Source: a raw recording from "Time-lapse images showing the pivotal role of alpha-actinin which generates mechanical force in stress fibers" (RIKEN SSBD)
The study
The authors express in mouse C2C12 myoblasts either an shRNA against all four isoforms of the actin crosslinker alpha-actinin or a non-targeting shRNA. They record myosin and actin in stress fibers, FRAP of GFP-actin on a stress fiber, and cell migration on glass or soft gel.

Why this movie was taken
It is one of several confocal recordings of single knockdown cells, collected alongside control cells for comparison. "actKO" in the file name means knockdown, not knockout. The live cell is on a fibronectin-coated dish, 3-8 h after seeding, at 37 C and 5% CO2. Green is myosin IIA-GFP; magenta is LifeAct-mCherry (filamentous actin, including stress fibers); overlap looks white. It is a single confocal plane, so anything outside that plane is missed. There are 21 frames, 30 s apart, from 0 to 10 min; 0.106 µm per pixel, field 101 µm wide. No stimulus or drug is recorded. Contrast is fixed separately for each channel, so colour balance does not give relative protein amounts. Drift and bleaching are uncorrected; gradual dimming or a colour shift is probably photobleaching.

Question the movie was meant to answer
How are myosin IIA and actin arranged in a cell with reduced alpha-actinin, and does either move or reorganise over 10 min?

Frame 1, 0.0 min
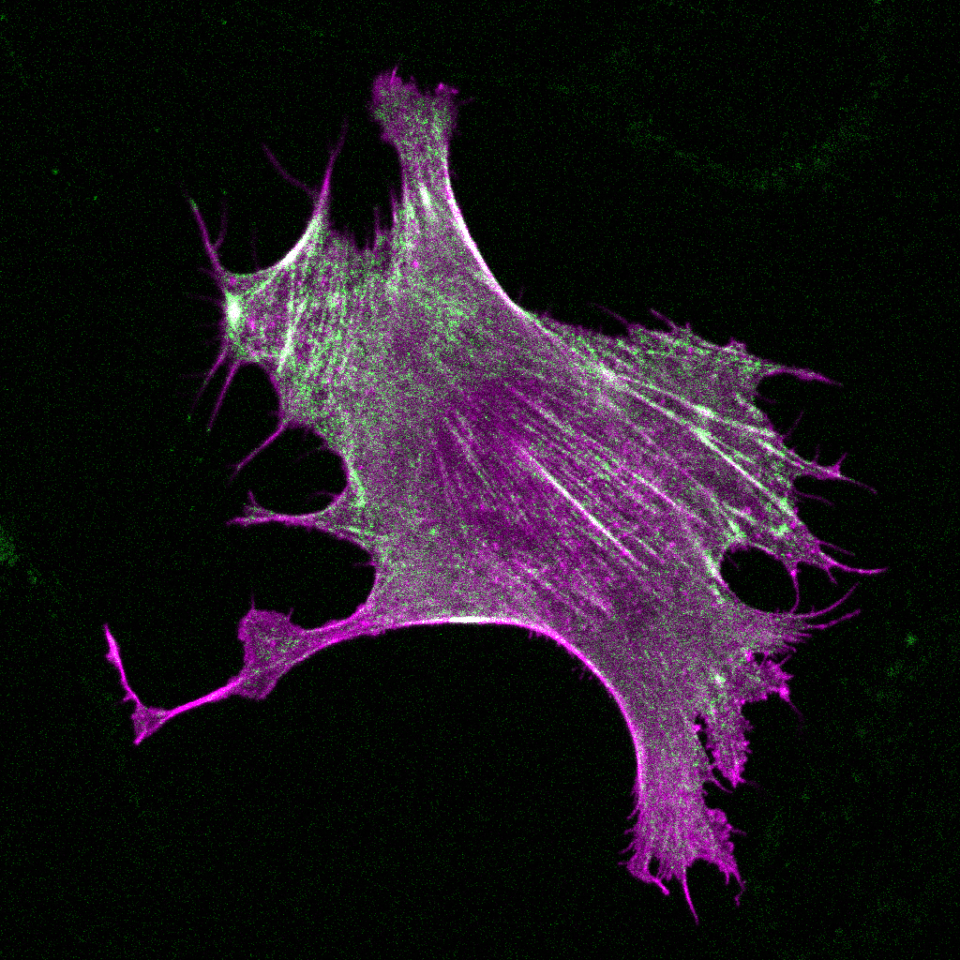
This is a C2C12 myoblast, a muscle precursor that crawls and pulls on fibronectin through integrin adhesions. Its stress fibers are actin bundles in which bipolar myosin IIA filaments slide actin, while alpha-actinin crosslinks it, typically in bands alternating with myosin. That crosslinking is thought to hold filaments together against myosin's pull, so depleting alpha-actinin tests whether myosin and actin stay in place or flow and reorganise.

The cell is well spread and probably under tension. Its edge curves inward between anchored extensions, and actin and myosin IIA are concentrated together along several of these arcs, as expected where contractile cables pull between adhesions. Despite the knockdown, actin still forms long, roughly parallel stress fibers through the centre and toward the broad spiky margin. Myosin IIA lies along many of them, often as short, broken segments, and also as scattered puncta, densest in the lobe with the bright myosin-actin focus at its edge. The filopodia, ragged protrusion tips and long thin process are rich in LifeAct but poor in myosin, consistent with actin assembly or bundling there. The myosin-poor central patch may lie beneath the nucleus.

One frame cannot show movement, and without a control cell none of this arrangement can be attributed to alpha-actinin loss.

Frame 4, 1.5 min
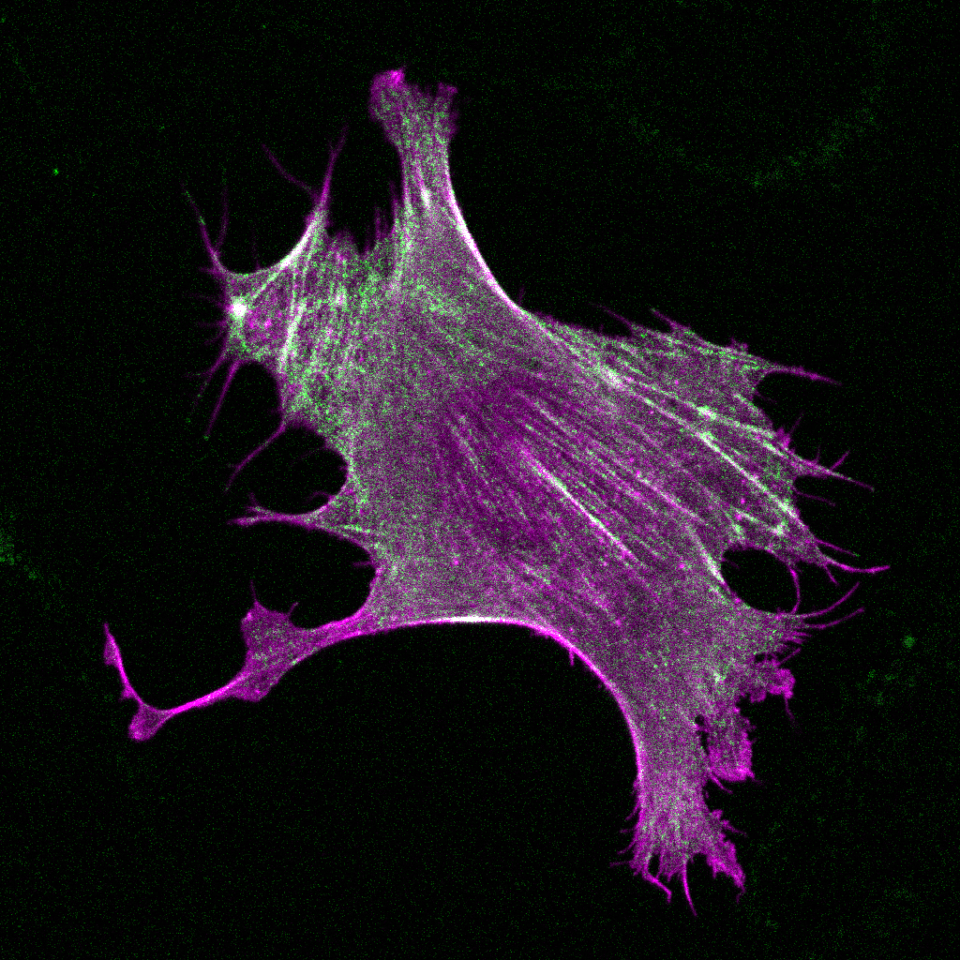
Over these 90 s the cell holds its contractile framework nearly still while actin remodels at the margin. The long central stress fibers, the cables toward the spiky margin and the concave arcs keep their places, so myosin's pull and the adhesions' resistance are probably close to balanced. Flow inside the fibers cannot be excluded: some myosin-actin thickenings on the fibers toward the spiky margin, and the myosin segment beside the side concavity, shift by about 0.3-0.4 µm, which is near the noise limit for so short an interval.

The clearest change is in the small lobe beside the lower extension, whose narrow, pointed tip broadens into a blunt front with a LifeAct-rich, myosin-poor edge. This fits local branched-actin assembly pushing the membrane outward. One corner of the opposite extension's tip also becomes rounder and more actin-rich, and the bend of the thin process swells from a point into a rounded knob.

The myosin-actin focus at the lobe edge becomes rounder and sits about half a micrometre further inward, possibly through local contraction, though so small a shift needs later confirmation.

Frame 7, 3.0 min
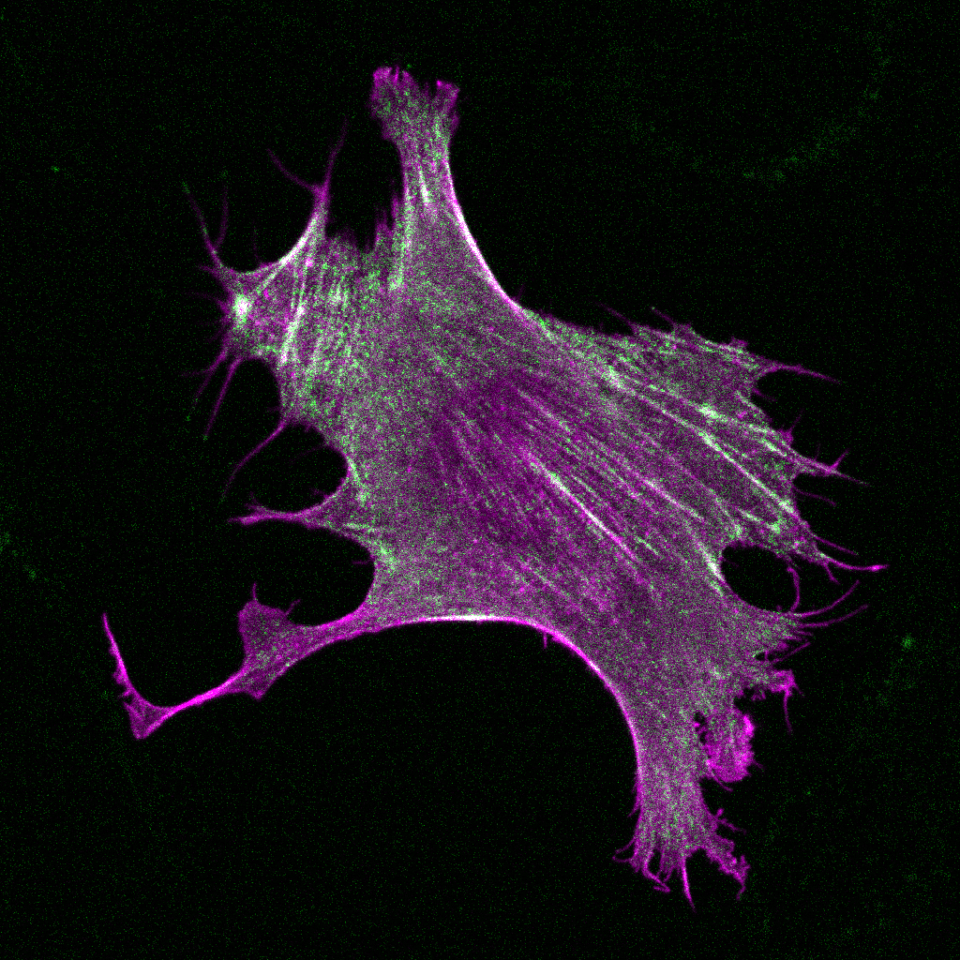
The cell's large bundles stay in position, but myosin IIA now travels along one of them. On a stress fiber between the bright central one and the cables of the spiky margin, a myosin segment slides 0.6-1 µm toward the margin, and the myosin-actin thickening where the upper concave cable meets the spiky lobe creeps the same way by about 0.3 µm. The brightest central fiber and the concave arcs do not move. Material is therefore sliding within some bundles without the bundles breaking or shifting, as might be expected if myosin pulls on loosely held filaments, although the cause is not shown here.

At the edge, gain and loss of membrane occur side by side. The small lobe beside the lower extension rounds out, and its LifeAct-rich, myosin-poor rim runs further up the outer side, consistent with actin assembly spreading along the edge. The neighbouring extension tip thins to narrower toes with curled filopodia, and the ruffle between that lobe and the spiky margin shrinks around a filopodium, probably because membrane between anchored spikes is withdrawing. The upper extension's second corner becomes fuller, and the bend of the thin process narrows to a point.

The myosin-actin focus shifts inward by only a few tenths of a micrometre and looks less compact, so sustained local contraction remains unproven.

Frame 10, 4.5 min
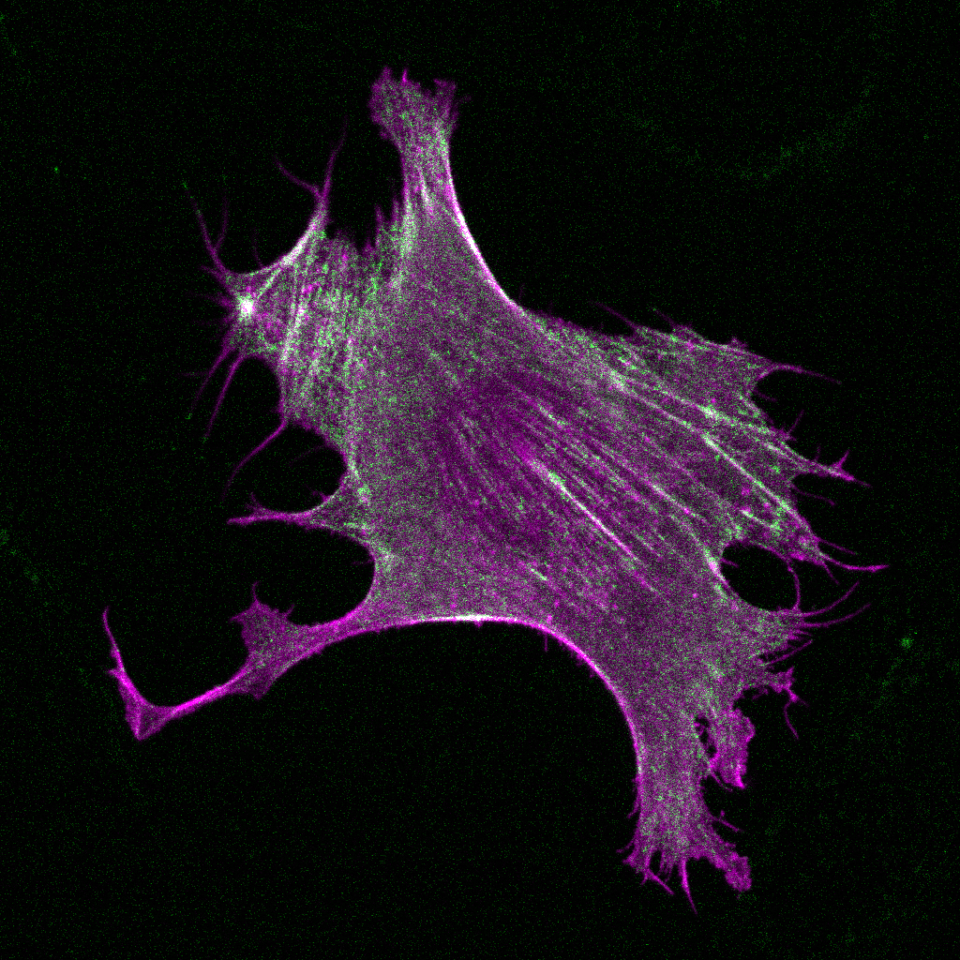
The cell keeps its bundles anchored while myosin IIA slides within them and actin assembly shifts from one protrusion to another. The small lobe beside the lower extension loses much of its LifeAct-rich rim and tapers to a point, while the gap at its base opens. Its earlier spread was therefore short-lived, probably because assembly slowed and unanchored membrane withdrew. The neighbouring toe does the reverse, filling out from a ragged tip into a rounded, actin-rich, myosin-poor front.

The myosin segment between the central fiber and the marginal cables slides a further 0.6 µm or so toward the spiky margin, and two myosin-actin thickenings on the cables there move the same way by about 0.3-0.4 µm and 0.2-0.3 µm. The brightest central fiber and the concave arcs stay put, so this is flow along particular bundles and not drift of the cell.

The myosin-actin focus tightens and moves roughly half a micrometre further inward, with the adjacent lobe edge following slightly. Because this repeats the earlier direction, slow local contraction is now more credible than drift.

A short myosin-actin segment near the lower arc becomes clearer and stays in place, while the bundle at the base of the upper extension becomes more diffuse; these could reflect local assembly and loosening, or small focus changes.

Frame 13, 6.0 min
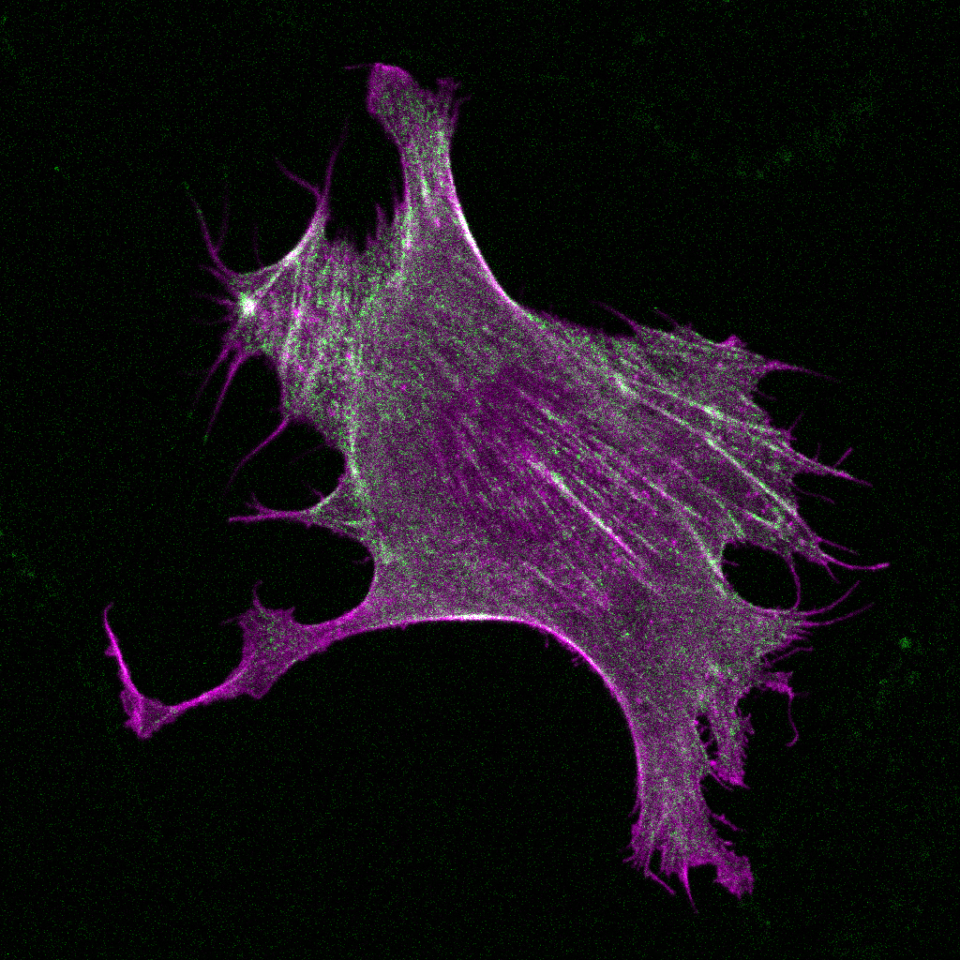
The myoblast continues to swap protrusions at its margin while myosin and actin move along some of its anchored bundles. One corner of the upper extension's tip changes from a ragged edge into a smooth, rounded, LifeAct-rich and myosin-poor front. This develops gradually over the interval, as expected if branched-actin assembly spreads along the edge. At the other end, the lower extension's toe broadens, and membrane partly fills the gap beside it. The small lobe next to it first rounds its tip, then narrows into a spiky remnant. This second failed advance suggests its adhesions are too weak or short-lived to hold new membrane, though they are not labelled here.

The myosin-actin thickening at the shoulder of the spiky lobe moves about half a micrometre toward the margin, and the next one outward follows by about 0.3 µm. Beside the side concavity, the short myosin segment now continues toward the focus-bearing lobe as a faint, nearly unbroken line with actin along it, either a bundle recruiting myosin or one entering the focal plane. The brightest central fiber and the arcs neither slide nor break.

The myosin-actin focus slows, advancing only about 0.2 µm. The short segment near the lower arc fades and the bundle at the upper extension's base sharpens again, which weakens my earlier reading of lasting assembly and loosening there.

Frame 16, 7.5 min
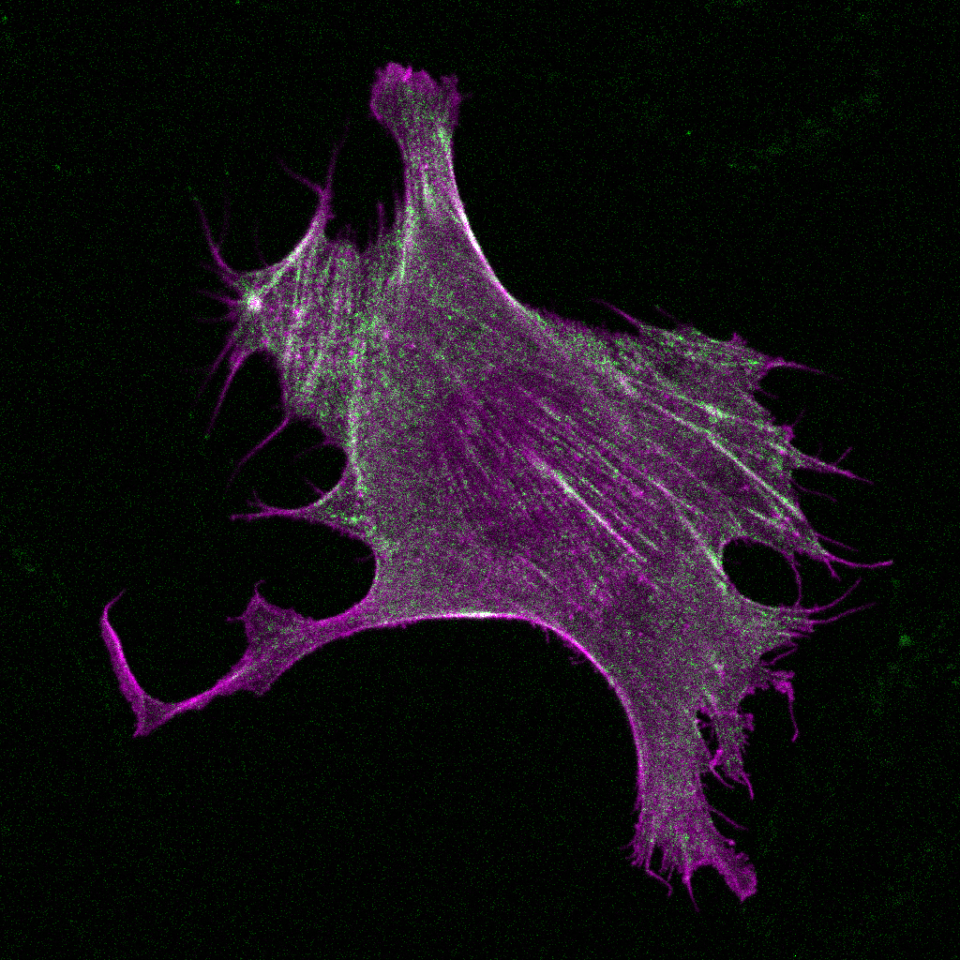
The myoblast keeps trading protrusions, and inward pulling at the myosin-actin focus picks up again. The focus advances about 0.4 µm in small, same-direction steps relative to the anchored filopodia. The earlier slowing was therefore temporary, and myosin-driven contraction working against a yielding edge is the likelier cause. The focus dims, but not clearly more than the bleaching cell around it, so it has not evidently lost myosin.

Along the new line beside the side concavity, myosin and actin slide about 0.3 µm toward the focus-bearing lobe while the line sharpens. The thickenings on the fibers of the spiky margin pause instead, and the outer one slips back by about 0.2 µm, so flow is uneven between bundles and in time. The brightest central fiber and the concave arcs neither move sideways nor break. A small hooked bundle near the spiky margin fades at the end, which could be local disassembly or a focus change.

In the upper extension, LifeAct-rich, myosin-poor membrane fills the notch between the two corners, turning the tip into one broad, scalloped front. Branched-actin assembly has probably spread sideways between points that were already anchored. The lower extension's toe instead narrows to a rounded finger, and the small lobe beside it thins further to a spike, as expected if unsupported membrane withdraws.

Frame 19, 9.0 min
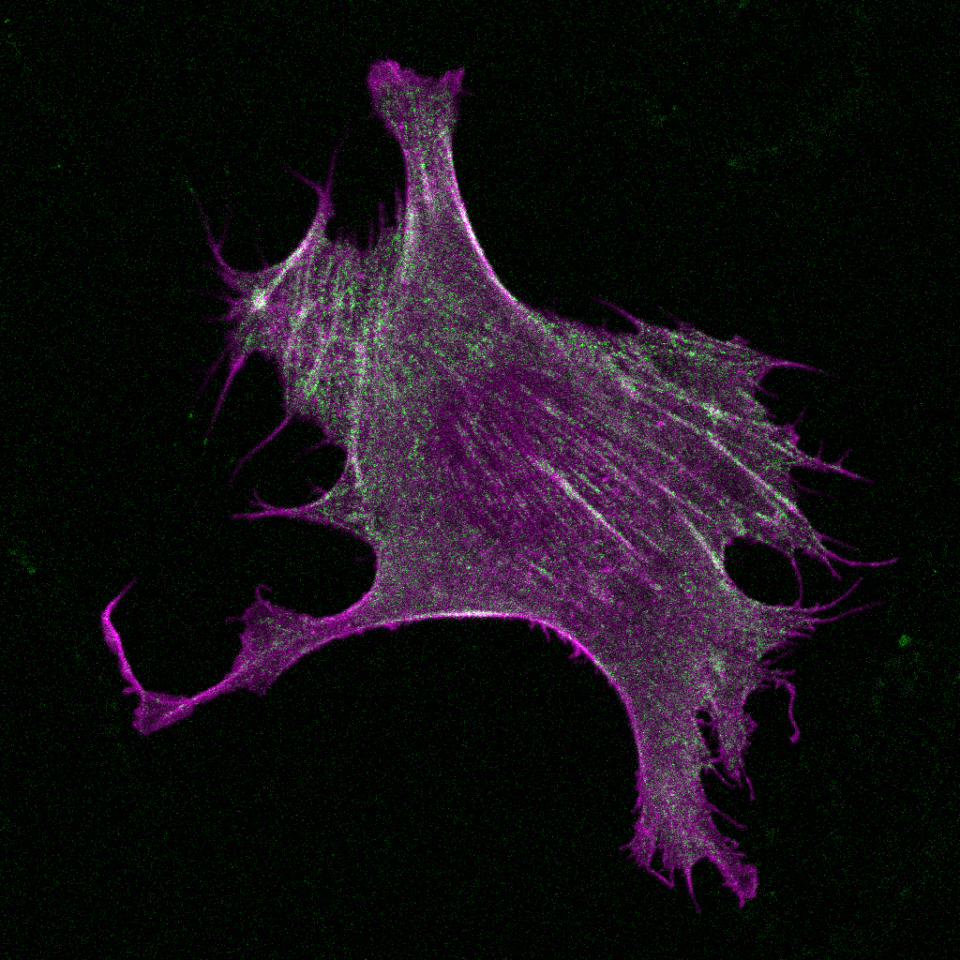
The myoblast keeps pulling its myosin-actin focus inward while material again slides along the fibers of the spiky lobe. The focus moves about 0.5 µm in small, same-direction steps. On the opposite side of the cell, the thickening at the shoulder of the spiky lobe resumes its travel toward the margin by about 0.4 µm, whereas the one further out hardly moves, so the stretch of fiber between them shortens. Opposite motions on the two sides exclude simple drift and fit separate, local contractions, although myosin activity itself is not measured. The brightest central fiber and the concave arcs hold position.

At the margin, gains and losses continue together. The middle of the upper extension's front sinks back between its two corners, while one corner stays rounded and the other extends into a point, so the tip as a whole does not shrink; the corners are probably better anchored. The lower extension's finger keeps about the same area. The ruffle between the small lobe and the spiky margin has nearly collapsed onto one long, curved filopodium. The thin process's far arm narrows while its bend fills out, perhaps as membrane and actin redistribute, and small LifeAct-rich spikes become more prominent along the outer side of the lower arc.

The short segment near that arc reappears in place, which favours focus or intensity fluctuation over repeated assembly.

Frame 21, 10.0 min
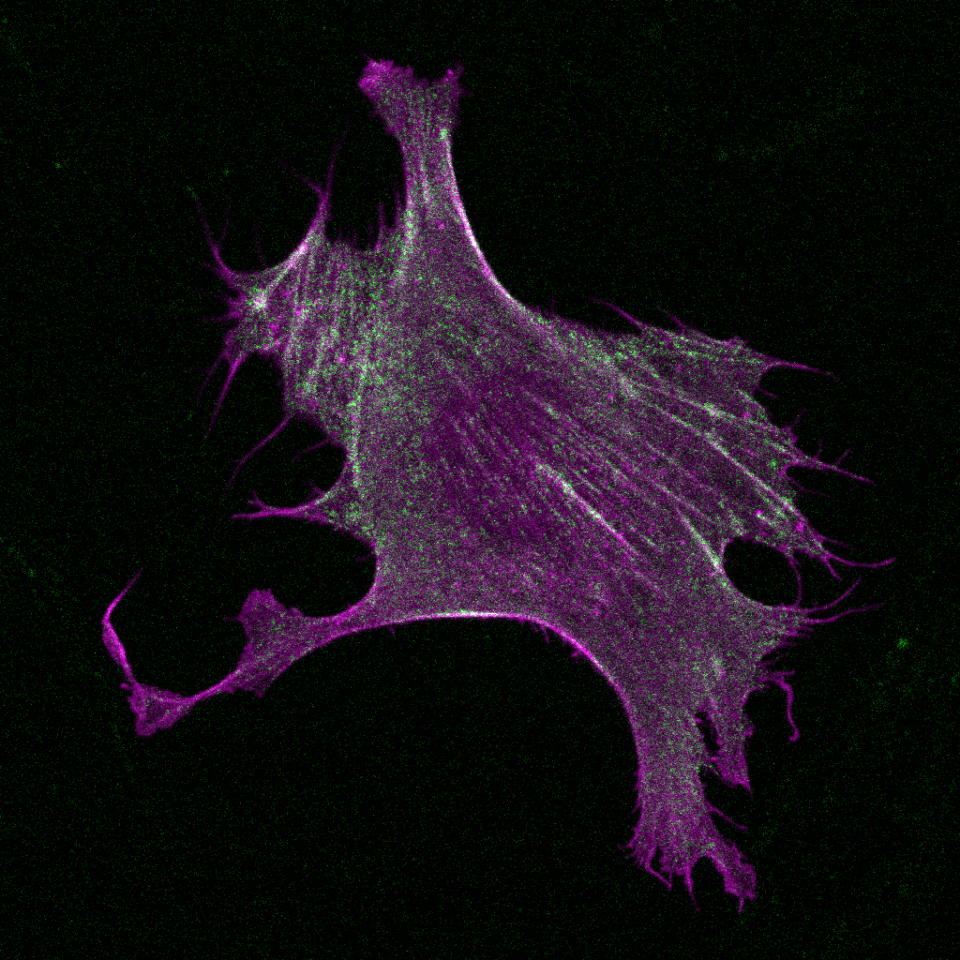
The myoblast ends the recording by renewing several protrusions while its contractile movements become too small to resolve. On the flap at the base of the thin process, membrane spreads around a curled filopodium, leaving a rounded, LifeAct-rich, myosin-poor lobe by 10.0 min. The small lobe beside the lower extension fills from a spiky remnant into a pointed wedge, and the rounded corner of the upper extension pushes outward by about 1 µm. Branched-actin assembly probably drives all three. Spikes along the lower arc meanwhile shorten.

The myosin-actin focus stops advancing, so its contraction looks intermittent; the myosin on the side line and on the fibers of the spiky lobe also shifts by no more than about 0.2 µm in this last minute. The short segment near the lower arc fades again, supporting fluctuation rather than lasting assembly.

Over 10 min this cell's large bundles neither break nor come apart, yet myosin IIA and actin do flow along several of them: about 2 µm for the thickening at the shoulder of the spiky lobe, about 1 µm for the next one outward, and 1-1.6 µm along the side line. That is movement within standing fibers, as reduced crosslinking might allow, but a single knockdown cell cannot assign the cause.

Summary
In this spread myoblast, myosin IIA pulls on actin cables held by adhesions, while actin assembly remodels the margin. Over 10 min the cell keeps its overall shape and spread area; its brightest central stress fiber and concave edge cables stay in place. The tips of its extensions turn over within minutes. The small lobe beside the lower extension becomes broad and LifeAct-rich by 3.0 min, shrinks to spikes by 7.5 min and refills to a wedge by 10.0 min. The upper extension's tip advances and notches but gains area, while the ruffle near the spiky margin collapses onto one filopodium. These fronts are myosin-poor, as expected for branched-actin protrusion.

Inside the standing framework, the contractile material moves. A myosin-actin focus at the lobe edge is drawn inward about 2.5 µm relative to anchored filopodia, with pauses. Thickenings and segments on fibers toward the spiky margin travel 1 to 2 µm toward that margin. A short myosin segment beside the side concavity, present at 0.0 min, slides toward the lobe and by 6.0 min is part of a longer line that remains. Both labels dim overall, probably through bleaching.

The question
With reduced alpha-actinin, the cell still has long actin bundles carrying broken myosin IIA segments and concave myosin-actin cables (0.0 min). Both persist at 10.0 min without visible breakage. Within them, myosin and actin do move: about 0.2 µm/min at the shoulder of the spiky lobe, about 0.1 µm/min at the next thickening (mostly by 6.0 min), up to about 0.5 µm/min for one myosin segment (0 to 5.0 min), and 0.1 to 0.15 µm/min along the side line. Reorganisation is otherwise local: the focus moves inward, the side line lengthens, and the bundle beside the enclosed gap becomes more distinct (6.0 to 10.0 min).

In two control cells from the same dataset, median myosin displacement was slower (0.035 to 0.044 against 0.064 µm/min here), but another knockdown cell (0.043) overlapped them, and image noise contributes to these figures. A review reports that depleting all alpha-actinin isoforms speeds myosin-driven flow of myosin II and actin along stress fibers (PMC11347286; it may summarise the study behind this recording). This cell fits that, but one cell cannot prove it.

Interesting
1. The focus moves inward at about 0.25 µm/min, leaving spikes at the edge. Its dimming is no more than the cell's own bleaching. It could be a contractile node pulling weakly anchored membrane. I am confident of the movement, less so of the cause. Blebbistatin or laser cutting of the attached bundle, with an adhesion marker, would test it.

2. The side line could be a stress fiber growing from the existing segment and joining the lobe's bundles to the concave edge, or one entering the focal plane. I am fairly sure it becomes clearer and that material slides along it, but not that it assembles. Z-stacks over time would separate these.

3. Near the spiky margin, the inner thickening moves outward about twice as far as the next one, so the fiber between them shortens by about 1 µm. This outward motion is opposite to the retrograde flow usual behind advancing edges. Perhaps one part of a fiber contracts while a poorly crosslinked part inward of it yields. I am confident of the movement, unsure of the mechanism. Faster imaging, substrate beads for drift, and more control and rescued cells would test it.

